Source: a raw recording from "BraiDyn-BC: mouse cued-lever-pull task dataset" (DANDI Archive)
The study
25 mice were imaged across the dorsal cortex over 15 sessions while water-restricted and head-fixed, learning to pull a lever with the right forelimb within 1 s of a tone and hold it for water. The collection was made to relate cortex-wide activity to movement and to behavioural change during learning.

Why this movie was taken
It is one excerpt of many, not chosen for what it shows: training day 14, female VGluT1-Cre::Ai162 mouse VG1-GC#53, awake. GCaMP6s in excitatory neurons reports population calcium, not single cells, through intact skull. Left panel: blue-excited fluorescence, fixed contrast. Right panel: blue minus violet dF/F (brighter = more active), from -4.9% to +27.8%, against each pixel's 25th percentile in this clip; some vessel signal may remain. Olfactory bulbs top, visual cortex bottom, left hemisphere left. 199 frames, 0-59.4 s, about 0.3 s each (9 raw frames averaged, so the 0.2 s tone is shorter than a frame). No scale. Tones: 3.9 s (missed), 10.8 s (pull too short), 17.0, 41.4, 54.5 s (successful). Water: 17.5, 41.7, 55.0 s. Lever pulls without a tone near 5.8, 26.0-27.5, 31.5, 35.7, 49.2 s. Licking accompanies most pulls.

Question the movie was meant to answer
How, where and when does dorsal cortical activity change, if at all, around tones, pulls, licking and water, compared with quieter periods?

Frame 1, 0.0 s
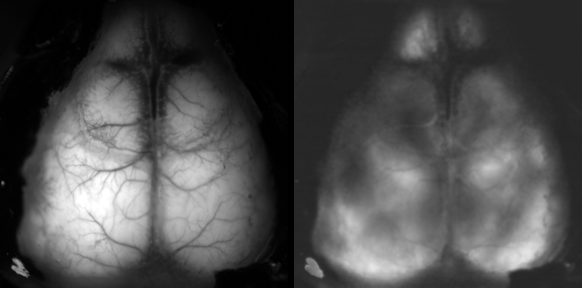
The dorsal cortex of this awake mouse is a sheet of linked motor, somatosensory, visual and association areas, in which VGluT1-expressing excitatory neurons carry GCaMP6s. When these neurons fire, calcium enters through voltage-gated channels and binds the sensor. Each patch therefore reports the pooled spiking and dendritic and axonal activity of many cells, smeared over hundreds of milliseconds by the sensor's slow decay. Thalamic input and long-range cortical and callosal connections normally make areas rise together, often as mirror-image pairs. After two weeks of training, a tone should prompt a right-forelimb pull, controlled largely by the left sensorimotor cortex, followed by water and licking. The excerpt asks how much of the cortex each step recruits.

No tone or pull is logged yet, but the mouse is touching the lick spout from 0.1 s, within this frame, and the cortex is not silent. Calcium is raised in paired medial patches, probably hindlimb and trunk somatosensory cortex, and along the posterior and lateral margins, including visual and probably whisker cortex. Frontal motor areas are dimmer, especially on the left. Licking, with the posture changes, whisking and sniffing that go with it, is a likelier source than undisturbed spontaneous activity. The right olfactory bulb looks weaker than the left mainly because its fluorescence is dimmer and dim tissue is damped in this map. One frame cannot show whether activity is rising or decaying, and the thin bright lines along vessels are probably residual haemodynamic signal.

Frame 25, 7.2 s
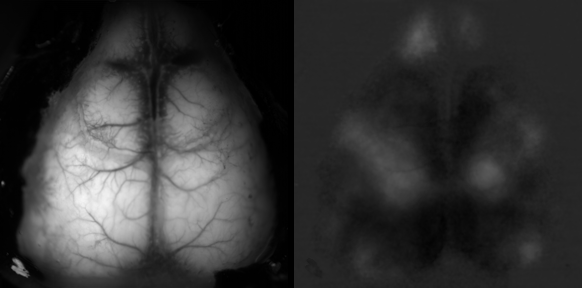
The cortex passes from a fading lick-related episode into a new, widespread one spanning the missed tone and the uncued pull. The opening activity declines after licking stops at 0.8 s: by 2.4 s most areas are quiet, with posterior visual patches persisting longest. From 2.7 s right visual cortex and the right hindlimb patch are already rising again, and a weak, broad rise is present by 3.6 s, before the tone. The midline strips, probably retrosplenial cortex, step up in the 3.9 s tone frame; frontal and sensorimotor populations follow in both hemispheres by 4.2 s, as licking begins (4.0–5.2 s) and body movement increases. The mouse thus answers the tone by licking without pulling, so tone, arousal and licking cannot be separated, and the activity near 4.8 s need not be preparation for the pull a second later.

At 6.0 s, just after the pull, frontal activity has eased and the left anterolateral patch, probably forelimb cortex, has strengthened while its right counterpart is falling. This fits commands to and feedback from the right forelimb, though the right hemisphere is also strongly active. The olfactory bulbs rise too, perhaps with sniffing.

By 7.2 s calcium has dropped widely, leaving a left sensorimotor band, a compact right patch, probably hindlimb cortex, and the bulbs; lingering firing and slow sensor decay could both sustain them.

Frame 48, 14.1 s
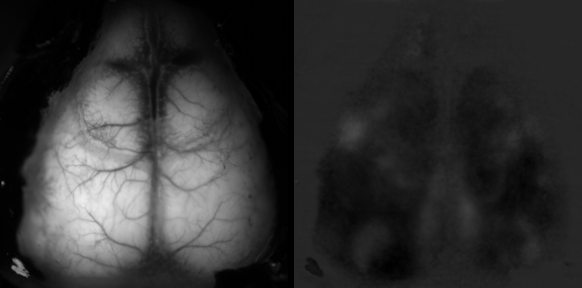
Between task events the cortex shifts to a medial and posterior pattern, then is recruited broadly around the second tone and its too-short pull. By 8.4 s sensorimotor and bulb activity has faded while paired strips along the midline, probably retrosplenial cortex, have risen. Posterior visual areas join by 9.6 s and outlast the strips, while frontolateral cortex falls below reference; with body movement low and no licks, this fits quiet-state network activity.

At 10.8 s, the tone frame, no widespread response is visible yet. It appears one frame later, at 11.1 s, as the pull (10.9–12.1 s) and licking (11.1–11.9 s) begin. By 11.7 s excitatory populations are active across frontal, sensorimotor and visual cortex in both hemispheres, so the response is not confined to the left forelimb area; sound, arousal, movement and licking overlap here. Bright midline vessels add some haemodynamic or motion contamination.

At 12.9 s visual and frontal-medial activity has eased, but bilateral sensorimotor cortex remains active and the bulbs have risen, as after the earlier pull. No water was delivered, so reward cannot explain this persistence; a second brief pull at 12.5 s and the slow sensor decay probably do. By 14.1 s most areas are quiet, leaving a small left anterolateral patch, possibly forelimb or orofacial cortex, and faint retrosplenial strips.

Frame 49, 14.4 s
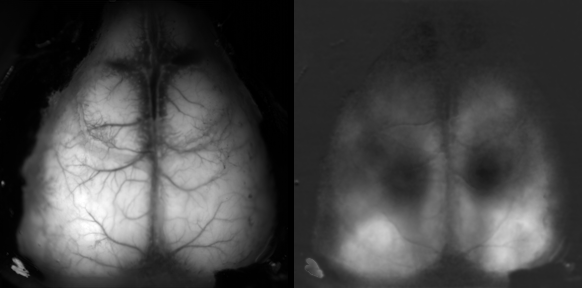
Excitatory populations in the visual cortex of both hemispheres switch from near quiet to strongly active within a single 0.3 s step, the sharpest onset so far. Paired posterior areas brighten almost together and now dominate, while retrosplenial strips and frontal motor cortex rise more modestly. The hindlimb and trunk somatosensory patches stay about as low as before, so they are probably left out rather than newly suppressed. The left anterolateral patch no longer stands out.

No tone, pull or water is logged here, and the pattern differs from the sensorimotor activity that outlasted both earlier pulls. Shared thalamic drive, from a change in light, an eye movement or a blink, could synchronise the two visual cortices; a spontaneous or arousal-linked event is equally possible. The rise is also visible in raw fluorescence, especially on the left, and vessels stay dark against it, so tissue calcium is a likelier source than vessel signal.

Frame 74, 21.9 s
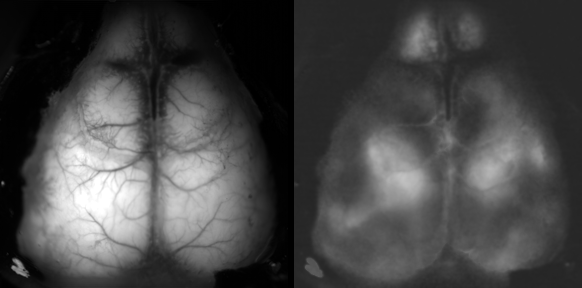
The first successful trial recruits cortex from an unusually quiet state and keeps sensorimotor areas active for over four seconds after water, for as long as the mouse goes on licking and pulling. The visual burst is gone by 15.6 s, so it was brief. Most areas then sit below their reference level, visual cortex especially, through reduced firing or perhaps a delayed blood-volume change left uncorrected. At 16.8 s, just before the tone, only a weak left anterolateral patch stands out.

A small broad rise begins at 17.1 s, after the tone and as licking (17.2 s) and the pull (17.3 s) start, so recruitment begins before water. By 18.0 s excitatory populations in frontolateral and sensorimotor cortex are active in both hemispheres, while visual cortex rises little. Sound, movement, licking and reward cannot be separated here, and bright midline vessels indicate contamination.

Frontal activity then eases, whereas paired sensorimotor patches, probably limb and trunk cortex, strengthen through 20.7 s and persist at 21.9 s. The left limb and trunk patch exceeds the right until about 20 s, as a right-forelimb pull would predict. The bulbs climb throughout. Lick contacts and lever displacement both last until about 22.3 s and body movement is at its highest of the clip, so the long response matches continued behaviour and cannot be credited to reward itself. A left posterolateral band, possibly whisker cortex, joins last.

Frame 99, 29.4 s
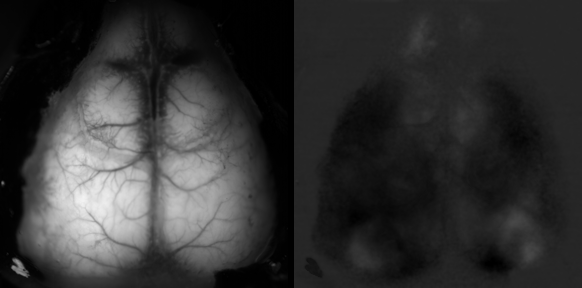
The cortex winds down as licking and pulling stop, then repeats much of the pull sequence without a tone or water. By 24.3 s the limb and trunk patches have faded while paired posterolateral areas, probably whisker cortex, and right visual cortex stay active and frontolateral cortex falls below reference. The bulbs peak here although licking ended at 22.3 s and body movement is almost nil, so their activity is partly independent of sensorimotor cortex; sniffing and whisking are plausible.

Frontal motor populations rise in both hemispheres from 25.5 s, about half a second before the logged pull and licking at 26.0 s, while limb and trunk cortex is still low; this is consistent with preparation or early movement commands. By 27.0 s frontolateral and sensorimotor cortex are active bilaterally, with a left visual patch. Frontal activity then drops first, leaving paired sensorimotor patches at 28.2 s just after the bulbs peak again.

By 29.4 s nearly everything is below reference except weak visual patches. Neither tone nor reward is therefore needed for this pattern. It ends sooner than after water, but licking lasted only one second here and pulling about one and a half, against five seconds of each after water, so the length of the behaviour accounts for the difference as well as reward does.

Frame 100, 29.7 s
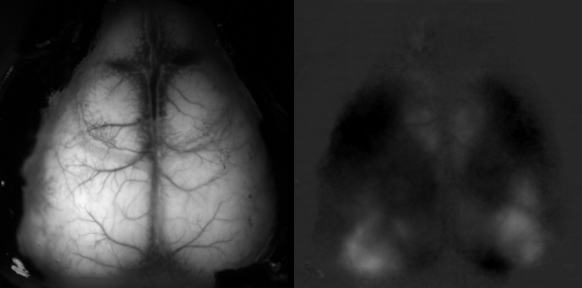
Excitatory populations in the visual cortex of both hemispheres become more active while frontolateral cortex falls further below reference, so the two ends of the cortex move in opposite directions within 0.3 s. The weak visual patches left after the uncued pulls now strengthen, the left more than the right. The left one forms an arc with a small medial focus, perhaps including higher visual areas around primary visual cortex. A medial part of right posterior cortex stays low, so recruitment is uneven. Medial frontal strips rise slightly and the left bulb fades.

As at 14.4 s, no task event is logged here, but this rise is weaker and comes with a frontal drop. An eye movement, a light change or spontaneous activity could drive the visual areas. Reduced firing after the pulls, with sensor decay, probably lowers frontolateral calcium, although delayed blood-volume change could exaggerate it. One step cannot show that either region influences the other.

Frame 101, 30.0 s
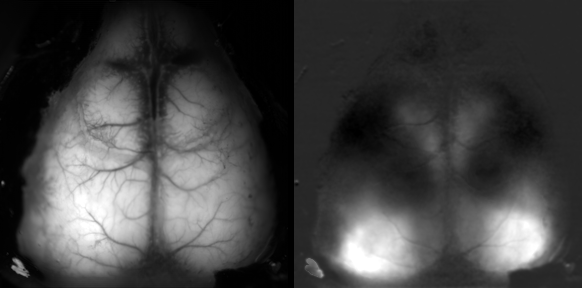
Excitatory populations across both visual cortices now fire strongly together, turning the patchy rise of the last step into a large, nearly symmetrical burst. The left arc fills in, and the medial right posterior area that had been below reference joins within 0.3 s, so its earlier exclusion was a brief lag. Retrosplenial and medial frontal strips rise more weakly, while limb and trunk somatosensory cortex stays low. Frontolateral cortex remains below reference but falls no further, so the opposite movement of the two ends has not continued.

The distribution closely resembles the 14.4 s burst, suggesting a recurring visual–midline state rather than a response to a logged task event. Shared visual input or an arousal-linked event could synchronise the hemispheres. Non-brain edges and a fragment outside the cortex also change, so slight motion or stray light may contribute, but the broad rise with darker vessels favours tissue calcium. The next pull is 1.5 s away, so preparation remains possible but unproven.

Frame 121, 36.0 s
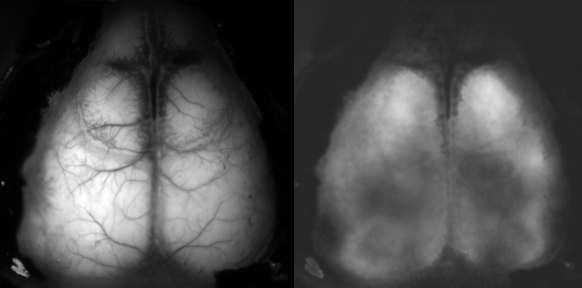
The cortex runs through one complete uncued pull cycle and starts another, each time passing from posterior to frontal activity. At 30.3 s the visual burst hands over: retrosplenial and medial frontal cortex peak and frontal motor cortex rises from below reference to about 10%, with no movement logged. All of this has collapsed by 30.9 s, before the 31.5 s pull, so it is unlikely to be sustained preparation. At 32.1 s, with lever and lick contacts, excitatory populations in frontolateral and sensorimotor cortex are active in both hemispheres, though bright midline vessels indicate contamination. By 33.0 s medial frontal activity has dropped while paired limb and trunk patches persist, and the bulbs peak at 33.3 s, after licking ends, again fitting sniffing or another partly independent drive.

At 35.4 s both visual cortices burst again (18–19%) while frontolateral and limb cortex sits below reference. One frame later, as the 35.7 s pull begins, frontal motor cortex jumps to 22–26% on both sides and medial frontal cortex to about 15%, while visual activity halves and limb cortex stays low. By 36.0 s activity is widespread, frontal cortex is just past its peak and limb and trunk areas begin to rise. A visual burst can thus come just before a pull as well as without one. The frontal surge, as uncued as it is unrewarded, probably reflects commands, arousal and early licking, with bodily feedback following.

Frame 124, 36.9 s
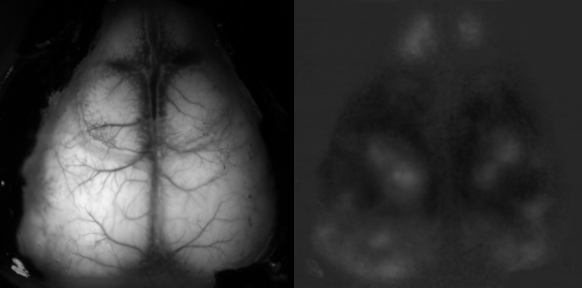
The pull-related activity collapses across most of the cortex within 0.9 s, with limb somatosensory patches outlasting frontal motor areas. Frontal excitatory populations have already fallen to about half their peak at 36.3 s, just as the left limb and trunk patch reaches its own peak; its right counterpart is weaker and becomes distinct only by 36.6 s. This left lead fits sensory feedback from the right forelimb, although the brightest focus lies posteromedially, probably in hindlimb or trunk cortex, so bracing may contribute.

The lever and lick contacts both end at about 36.3 s. By 36.9 s frontolateral cortex is below reference, both limb patches persist but are dimming, and weak visual activity remains. So fast a fall suggests that firing stopped with the movement; because GCaMP6s decays slowly, uncorrected blood-volume change may deepen the dip. The bulbs rise only slightly while cortex falls, much less than after the earlier pulls. The response is as brief as the half-second of behaviour it accompanies, in contrast to the prolonged licking and pulling after water.

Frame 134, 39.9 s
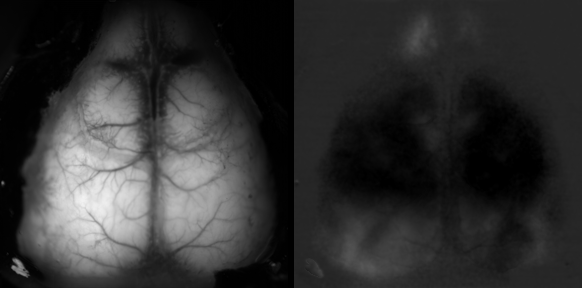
With no tone, pull, lick or water logged and body movement low, the cortex cycles through a deep quiet phase, a visual burst and a midline phase, then falls quiet again within three seconds. By 37.5 s frontolateral and sensorimotor populations are well below reference and the limb patches have nearly gone, while retrosplenial strips stand out faintly.

At 38.4 s both visual cortices fire, most strongly along their posterior rims, and frontal cortex rises more weakly, but limb and trunk cortex stays low. Retrosplenial and frontal activity peaks a frame later, when visual activity is already falling. By 39.0 s paired ovals, probably primary visual cortex, have dropped below reference, while retrosplenial and medial frontal cortex remain active. This repeats the posterior-to-anterior handover within the visual–midline state, though so fast a visual fall may include blood-volume change.

The bulbs dip as cortex rises, and the left recovers by 39.9 s as frontal and sensorimotor cortex falls again. Unlike the burst at 35.4 s, this one is not followed by a pull, so the handover does not depend on movement; eye movement, arousal or intrinsic rhythm remain possible.

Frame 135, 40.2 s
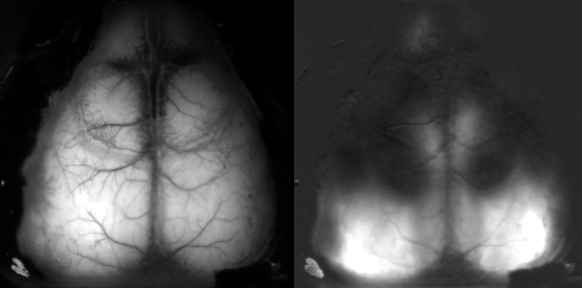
Excitatory populations in both visual cortices fire together again, turning a quiet, patchy posterior state into one of the strongest bursts so far within 0.3 s. The right posterior area that had been below reference is recruited along with its neighbours. So fast a rise from low calcium needs new spiking, not slow sensor decay. Retrosplenial strips and paired medial frontal patches, probably secondary motor and cingulate cortex, rise more weakly. In other work these areas are connected with visual cortex, so shared network drive is plausible.

Limb and trunk cortex stays low as paired dark ovals, while frontolateral cortex recovers only to near reference and the left bulb fades. Edges outside the brain shift, so slight motion may contribute, but raw posterior fluorescence also rises.

The next tone is 1.2 s away and cannot have evoked this. Coming only 1.8 s after the last burst, it argues against a regular slow rhythm; an eye movement, light change or arousal remains possible.

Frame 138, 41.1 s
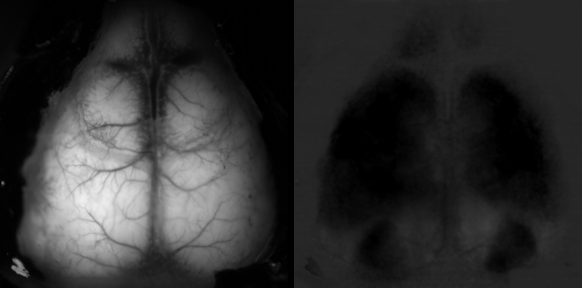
Excitatory populations fall quiet together across the cortex, ending the visual burst and leaving a deep low just before the 41.4 s tone. Visual activity drops by about half within 0.3 s, and its probable primary areas empty fastest. By 40.8 s they form paired ovals dimmer than the surrounding higher visual and retrosplenial cortex, and by 41.1 s they are below reference. This repeats the order after the 38.4 s burst, but now medial frontal activity fades too.

Frontolateral and sensorimotor cortex, never recruited by the burst, sinks slowly at first and then steeply between 40.8 and 41.1 s, almost symmetrically. Shared loss of excitatory drive, perhaps a synchronised low-firing state, could explain this. Raw fluorescence also dims, but so fast a fall may include uncorrected blood-volume change. The bulbs decline as well.

The tone will therefore arrive in a quiet cortex, as before the first success; two cases cannot show that quiet aids performance.

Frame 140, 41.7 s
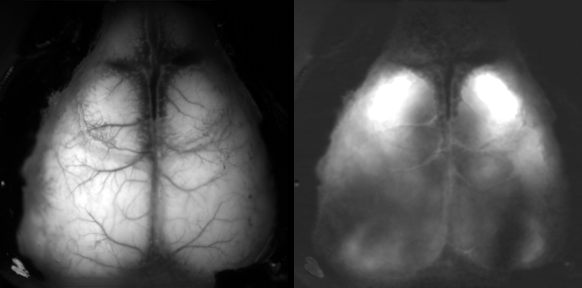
Excitatory populations in frontolateral motor cortex of both hemispheres ignite out of the deep quiet, going from below reference to strongly active within the tone frame, then to the top of the display range by 41.7 s. Lateral sensorimotor cortex, probably orofacial and forelimb areas, rises with them more weakly. Limb and trunk cortex lags, with a faint right patch appearing only at 41.7 s, again placing frontal before somatosensory recruitment.

Because the first surge precedes the logged water, reward is unlikely to start it. The pull is logged 0.1 s and licking 0.2 s after the tone, so sound, preparation, movement and early licking fall within one averaged frame. The uncued pull at 35.7 s brought a frontal surge of nearly the same size, so a tone is not required for it. Near symmetry suggests more than right-forelimb commands; in other work, anterolateral motor cortex helps plan and drive licking.

Visual cortex recovers mostly around its lateral rim, while the probable right primary area stays low, unlike the earlier bursts. The bulbs do not join. Midline vessels turn from dark to bright by 41.7 s, so some contamination now adds to the signal.

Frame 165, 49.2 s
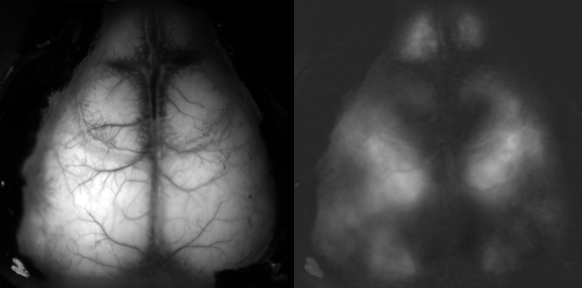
Excitatory populations hand over from frontal motor cortex to limb and trunk somatosensory cortex, which then stays active for more than seven seconds after water. By 42.9 s the frontolateral surge has largely collapsed, while the paired patches are strong, the left more so, and the bulbs are rising. Sensor decay cannot sustain this for so long, so firing must continue. Lick contacts continue until 48.5 s, the lever is displaced almost throughout and body movement stays high, so ongoing licking, forelimb holding and posture are the likely drives. The patches persist at 48.0 s after midline vessel signal has faded, arguing against contamination as their source.

As after the first success, a left posterolateral focus, probably whisker cortex, joins late: it appears by 44.1 s, while visual cortex is low, and peaks at 45.9 s. A broader rise at that moment, including frontal, retrosplenial and left visual cortex, follows a re-pull of the lever at 45.4 s; renewed movement or arousal could drive it.

From 48.3 s, before the uncued pull at 49.2 s, activity extends anterolaterally from both patches, probably into forelimb and orofacial cortex, and remains there at the pull. Frontal cortex stays modest, so this pull starts from an already engaged somatosensory state, without an obvious frontal lead at this sampling. Two rewarded trials now show prolonged activity, but in both it spans prolonged licking and pulling, so the reward's own share stays open.

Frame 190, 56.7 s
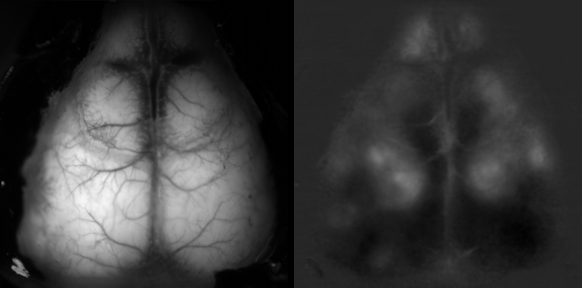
The cortex leaves the uncued pull through a visual–midline state, then is recruited by a third successful trial. Sensorimotor activity is at about half by 50.4 s and nearly gone by 51.0 s. A visual burst at 51.3 s, larger on the right, passes to medial frontal and retrosplenial cortex at 51.6 s, while limb and trunk cortex stays low. By 52.8 s mainly the midline strips remain, repeating the earlier visual-to-midline handover, and lateral sensorimotor cortex is below reference.

At 54.3 s visual cortex fires strongly again, but far more on the right (20% against 7%), so the hemispheres need not be driven equally; lateralised visual input or spontaneous activity could explain this. Quiet visual cortex is therefore not required before success, although sensorimotor cortex was again low.

Recruitment begins at 54.9 s, with the first lick (54.7 s) and pull (54.8 s). By 55.5 s, after water, frontolateral and sensorimotor cortex is active bilaterally, with strong midline-vessel contamination. By 56.7 s that signal has eased, limb and trunk patches persist, the bulbs have risen and visual cortex has fallen below reference. A right lateral focus, possibly orofacial or whisker cortex, also stands out. The sequence matches the earlier rewarded trials, with licking and lever holding continuing, but limb and trunk activity peaks lower, near 12% against 17–23%.

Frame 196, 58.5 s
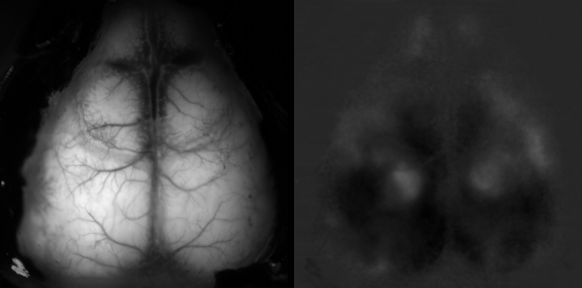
The sensorimotor response to the third reward contracts rather than ending at once, while the lever is still displaced. A left posterolateral band, probably whisker cortex, brightens for about one frame at 57.0 s and is back to baseline by 57.6 s. At roughly 3%, against 12–15% after the two earlier successes, it is too small and brief to count firmly as the same late recruitment.

In the left limb and trunk patch, the anterolateral focus, probably forelimb cortex, fades while the posteromedial focus, probably hindlimb or trunk, persists. Both medial foci hold steady from 57.9 to 58.5 s, although licking stops at 57.9 s and overall body movement is low. Some firing therefore probably continues 3.5 s after water without licking, perhaps driven by holding the lever, posture or bracing. The right lateral focus also persists as a strip, possibly orofacial cortex. The bulbs stay strong until about 57.6 s, then decline as licking ends.

Right visual cortex reaches its low at 57.3–57.6 s, recovers by 58.2 s, then dips bilaterally. Reduced firing or delayed blood-volume change could explain this. Midline vessel signal fades early while the patches remain, favouring tissue calcium as their source.

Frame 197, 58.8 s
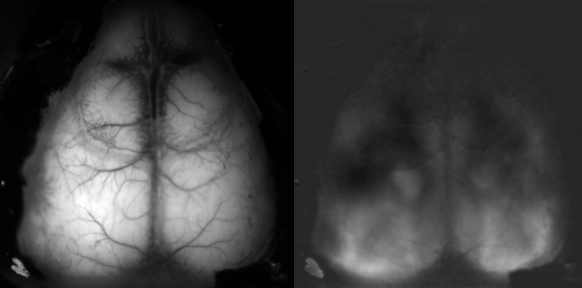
Excitatory populations in both visual cortices fire together, rising from near or below reference to strong activity within 0.3 s and ending the posterior quiet after the third reward. So fast a rise needs new spiking. It is strongest along the posterior and lateral rims, while the left centre, probably primary visual cortex, is weaker, so higher visual areas may be engaged more at this moment. Retrosplenial and medial frontal strips rise modestly, again matching the visual–midline state.

The limb and trunk foci keep the level of the last frame, the left clearer than the right, and stand out less only because their surround has risen. The burst therefore overlaps the tail of the bodily response and does not require those areas to be silent first. Left lateral cortex in front of the burst stays low, and the right lateral strip and bulbs fade, perhaps as sniffing eases after licking stopped at 57.9 s.

The lever is still displaced but no new event is logged and body movement is low; an eye movement, arousal or spontaneous activity could drive the burst. A bright fragment outside the brain rises in step with visual cortex, as it has through the clip, while raw frontal fluorescence stays flat. That fits light scattered from the active cortex rather than a change in illumination, and darker vessels favour tissue calcium.

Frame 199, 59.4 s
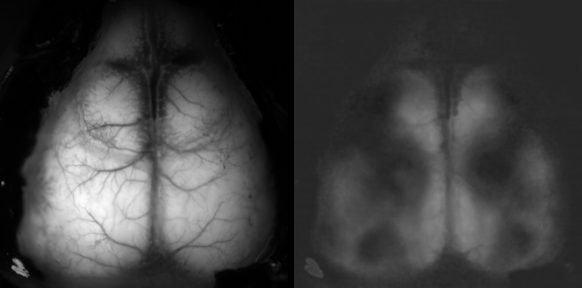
Excitatory populations hand the visual burst over to the midline network within 0.6 s. Probable primary visual cortex empties first, forming paired ovals well below their surround and near reference by 59.1 s, while medial frontal cortex rises and then strengthens with the retrosplenial strips through 59.4 s. This repeats the visual-to-midline order seen after earlier bursts. The midline vessels are dark against both strips, favouring tissue calcium, although the steep visual fall may include blood-volume change.

The limb and trunk foci largely fade, so the bodily response to the third reward ends about four seconds after water and one and a half after the last lick, around the time the lever is let go (59.4 s). Lateral cortex, probably whisker or orofacial, instead rises slightly on both sides: the right peaks at 59.1 s, and the left recovers from below reference. The right strip's fading at 58.8 s therefore did not mark a lasting end to its activity.

No new event is logged and body movement is low, so the cortex probably returns to its recurring between-trial state, with whisking or arousal possible contributors.

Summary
Excitatory neurons across the dorsal cortex form linked motor, sensory and association networks, and GCaMP6s reports their pooled activity with slow decay. In this awake, trained mouse, the cortex moved repeatedly between two main patterns. Around tones, pulls and licking, populations in both hemispheres became active. Frontal motor areas clearly rose first in three cases (25.5, 35.7, 41.4 s), followed by limb and trunk somatosensory cortex; in most others they rose within the same frame. The olfactory bulbs followed limb cortex by about 0.6 s on average. This order fits commands, arousal and licking followed by bodily feedback. After water at 17.5, 41.7 and 55.0 s, somatosensory activity lasted about four seconds or more, but so did licking and lever displacement; after unrewarded pulls, both the behaviour and the activity were mostly shorter.

Between events, with body movement low, visual cortex fired in abrupt bursts (14.4, 30.0, 35.4, 38.4, 40.2, 51.3, 54.3, 58.8 s), several of which passed to retrosplenial and frontal cortex. Deep, widespread quiet also occurred (29.4, 41.1 s). At 59.4 s the midline pattern dominates as limb and trunk activity ends.

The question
Partly answered. Pulls, cued or not, coincide with broad bilateral activity in frontal and sensorimotor cortex, not just the left forelimb area (11.7, 18.0, 27.0, 35.7–36.0, 41.7 s). The missed tone brought licking and the same broad activity without an immediate pull (4.2–5.1 s), on top of an already rising episode. The 49.2 s pull instead shows strong somatosensory and modest frontal activity. Limb and trunk activity followed overall body movement closely across the minute (r about 0.8 in two-second means; 0.8 and 0.9 in excerpts from two other days of this mouse). Activity after water is longer (20.7–21.9, 42.9–48.0, 56.7–58.5 s) because, at least in part, the mouse keeps licking and holding the lever. Quieter periods are not uniformly silent: they alternate low calcium (29.4, 41.1 s) with visual–midline activity (30.0, 59.4 s).

Tone, pull, licking and reward overlap within a few averaged frames, so their separate effects are unresolved. A frontal surge as large as the cued one at 41.4 s accompanied the uncued pull at 35.7 s, so the tone is not necessary for it. Trials are few, vessel contamination is present at several pulls, and one excerpt cannot address learning.

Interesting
1. Visual bursts recur at rest, and frontal cortex often peaks one frame later (30.3, 35.7, 38.7, 51.6 s), after which probable primary visual cortex empties before midline cortex (39.0, 40.8, 59.1–59.4 s). Similar bursts appear at rest on days 11 and 13. One, at 35.4 s, came just before a pull. This could be an internally generated sequence or a response to eye movement or light; in mouse primary visual cortex, saccades bring a non-visual pulvinar input as well as a visual one (PMC9534749). Raw frontal fluorescence stayed nearly flat in most bursts, so a change in illumination is unlikely. The order is fairly certain, the cause is not. Pupil and eye video, recordings in darkness and electrophysiology would test it; separate blue and violet traces would check whether blood volume exaggerates the visual fall.

2. The olfactory bulbs often peak as cortical activity fades (24.3, 27.9, 33.3 s), once with the body still and licking over. Sniffing after a pull could explain the timing; in awake mice, bulb output-cell calcium follows sniffs (PMC3610170). The apparent left excess is mostly display damping of the dimmer right bulb, because both bulbs vary by a similar percentage in raw fluorescence. Timing is moderately certain, mechanism speculative. Respiration recording would help.

3. Probable whisker cortex joins late after the first two rewards (21.9–24.3, 44.1–45.9 s) and only faintly after the third (57.0 s), suggesting whisking or facial contact during long licking bouts. Confidence is low, because area identity is inferred and the third case is weak. Whisker mapping, face video and water delivered without a pull could separate whisking, drinking and reward.

